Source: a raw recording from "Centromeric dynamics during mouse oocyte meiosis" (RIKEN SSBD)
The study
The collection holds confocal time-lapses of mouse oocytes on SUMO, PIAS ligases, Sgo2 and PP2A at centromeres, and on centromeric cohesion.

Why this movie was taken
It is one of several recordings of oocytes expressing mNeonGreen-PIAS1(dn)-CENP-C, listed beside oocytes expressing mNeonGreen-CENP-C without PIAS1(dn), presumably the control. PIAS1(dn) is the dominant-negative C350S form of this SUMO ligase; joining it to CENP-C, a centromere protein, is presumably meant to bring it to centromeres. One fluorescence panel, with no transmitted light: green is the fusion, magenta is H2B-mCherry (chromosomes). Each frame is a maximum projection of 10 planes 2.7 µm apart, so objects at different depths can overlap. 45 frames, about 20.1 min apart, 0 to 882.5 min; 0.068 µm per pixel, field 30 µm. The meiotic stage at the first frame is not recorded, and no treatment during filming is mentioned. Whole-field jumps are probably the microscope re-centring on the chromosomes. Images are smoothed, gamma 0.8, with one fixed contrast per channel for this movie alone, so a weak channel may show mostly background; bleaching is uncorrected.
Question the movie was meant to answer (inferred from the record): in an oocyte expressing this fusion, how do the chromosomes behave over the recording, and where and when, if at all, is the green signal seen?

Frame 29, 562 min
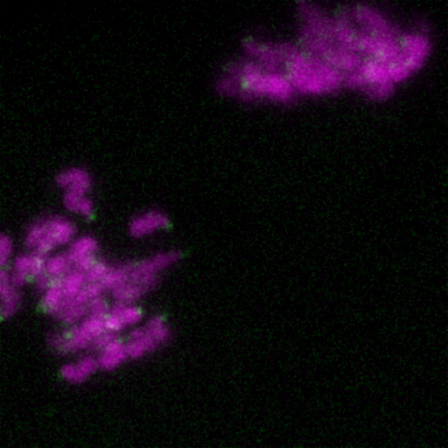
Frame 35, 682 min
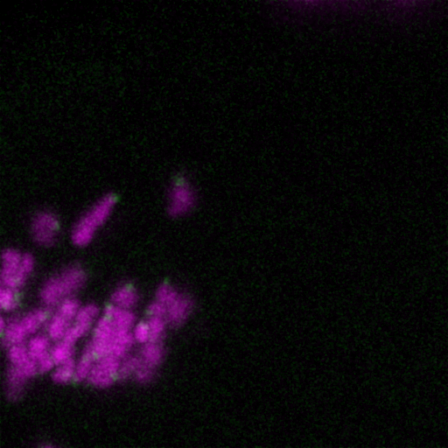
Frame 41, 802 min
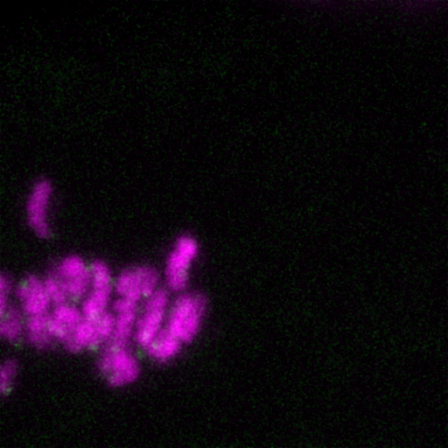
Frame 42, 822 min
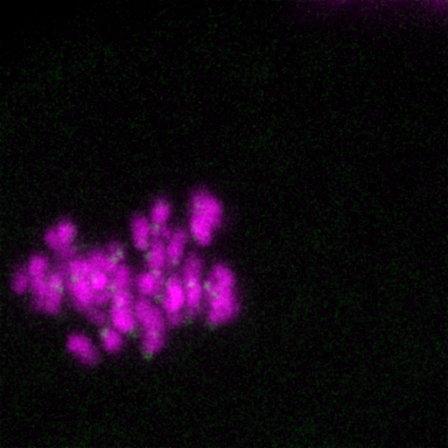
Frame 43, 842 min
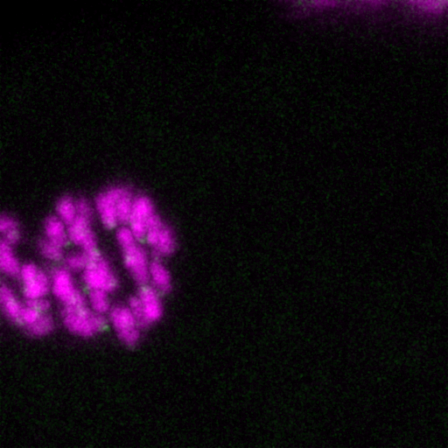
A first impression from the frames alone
Slim, single-focus bodies leave and rejoin the meiosis II group without a coordinated anaphase II. Seen: from 562 min, slim rods stand outside the main group, several with one fusion focus at the outer tip (602, 622, 662, 682 min). Others point the focus back toward the group (one at 642 min, another at 662 min). Their number fluctuates, and the main group never becomes a stable plate. Established: an intact sister pair bi-oriented in meiosis II should show two foci close together near its middle and be held at the equator. Inference: some sisters have lost centromeric cohesion, perhaps because PIAS1(dn) at centromeres weakens Sgo2-PP2A protection in anaphase I. Loss is probably partial, because closely paired foci still appear on some bodies. Unresolved sister pairs attached to one pole remain possible.

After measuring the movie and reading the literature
Loose single chromatids around the meiosis II group
In three of three eggs examined that carry a centromere-targeted, inactive SUMO ligase, small rods mostly showing one centromere signal lie outside the main chromosome group after the first division, probably sister chromatids that came apart too early, which fits what is already published about SUMO and PIAS.

First, what could not be shown. The claim needs a count of centromeres per body in spreads or z-stacks, which projections cannot give; nothing shows that bodies rejoin, because none can be followed at 20 min; and the main movie does not contain a convincing count above 20 bodies.

What is seen: from 562 min, small rods stand outside the main group in 11 of 17 frames, and close-ups show one green focus at one tip. Among 34 detections, 20 have one focus, 14 none and none two at a middle threshold, but 9 show two or more at the lowest, noisiest one. In a CENP-C-only oocyte in meiosis II, isolated bodies are larger (4.1 v 2.9 µm²) and show two or more foci in 5-9 of 10 at the same thresholds.

The scatter is present in 3 of 3 fusion oocytes examined. It is not persistent in 2 of 2 CENP-C oocytes that reach meiosis II: one has outliers in 2 of 21 late frames, although 2-3 in each of three early frames, and the other's lie in a second, probably polar-body, group. Five oocytes cannot reach statistical significance. The strongest single test is oocyte L25: its scattered bodies lie inside the egg and exceed the 20 expected of intact dyads in 6 of 7 frames, while the control never does.

Could projection have produced it? Overlap can hide a second focus and merge bodies, so part of the single-focus count may be false; it cannot create more than 20 bodies or the difference from controls, which were projected the same way. Fixed contrast per movie and fading green add uncertainty.

Best reading: some sisters have lost cohesion (about 85% here). The cause is untested: expression was not matched and the fusion covers whole chromatin early. The first reader's mechanism, weaker Sgo2-PP2A protection in anaphase I, is not testable here. I had favoured loss after anaphase I from large two-focus bodies at 521 min, but L25 already has small single-focus bodies at a comparable stage, so timing stays open. The lack of anaphase II is normal for an unfertilised egg.

The source study, unread, is by its title about exactly this, and a citing paper reports that PIAS is needed for pericentromeric cohesin after anaphase I. Scatter and tracked return of single chromatids are shown in PMC9858517 after Rec8 degradation. The observation is real in part, its reading is probable, and nothing is left as established new knowledge.

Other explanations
1. Intact dyads, misaligned or attached to one pole, with the second focus hidden by projection, blur or dim green: about 12% for the main movie as a whole; mixture with single chromatids is likely. For: 9 of 34 show two or more foci at the lowest threshold; early dyads also scatter in control L21. Against: small area, and two foci found in 5-9 of 10 control bodies at the same thresholds; cannot explain >20 bodies in L25. 2. Polar-body chromosomes: about 3% for the main movie, which has no transmitted light; excluded for L25 by transmitted light. 3. Overexpression or imaging damage as the cause of separation rather than centromeric PIAS block: not excluded; CENP-C-only oocytes argue against imaging alone. 4. Normal slow congression: explains L21's three early frames, not scatter lasting to 742 min here or to the end of L25. Numbers for 3 concern cause, not whether sisters are separate.

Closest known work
Nearest opened: PMC9858517 (passages): partial Rec8 degradation in mouse MII eggs; single chromatids scatter and about 62% of misaligned ones return to the equator within 3 h, with tracking. Same behaviour; differs in cause, and it proves return, which this movie cannot. PMC12436617 (passages): states the PIAS requirement after anaphase I, citing Ding 2018; itself finds single chromatids when separase escapes cyclin B1 inhibition. Same outcome, different cause. PMC8013787 (passages): deprotection in MII; nothing on SUMO in the passages read. Ding 2018: not openable; same system and conclusion by title and citation. PMC5454377: abstract only, premature separation in aged MII eggs. Left as new: nothing established.

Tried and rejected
First, loose focus counter: up to 7 foci on a control body, noise; replaced and swept over four thresholds. Area drop within the main movie (5.18 to 2.94 µm², p=0.035): kept only as a hint; 9 early detections, two of which in the gallery lie by the second clump, and detections repeat over frames. The p values against L21 are likewise not independent and are not relied on. Later-loss timing from my first draft: withdrawn after L25 frames 36-37. H2B content as ploidy test: rejected, projections overlap and group is cropped. Body count as a test in main movie: run, did not exceed 20 convincingly. Tracking: not possible at 20 min. CENP-C L17: not an MII control. L24 and CENP-C L5 not opened (limit of five).

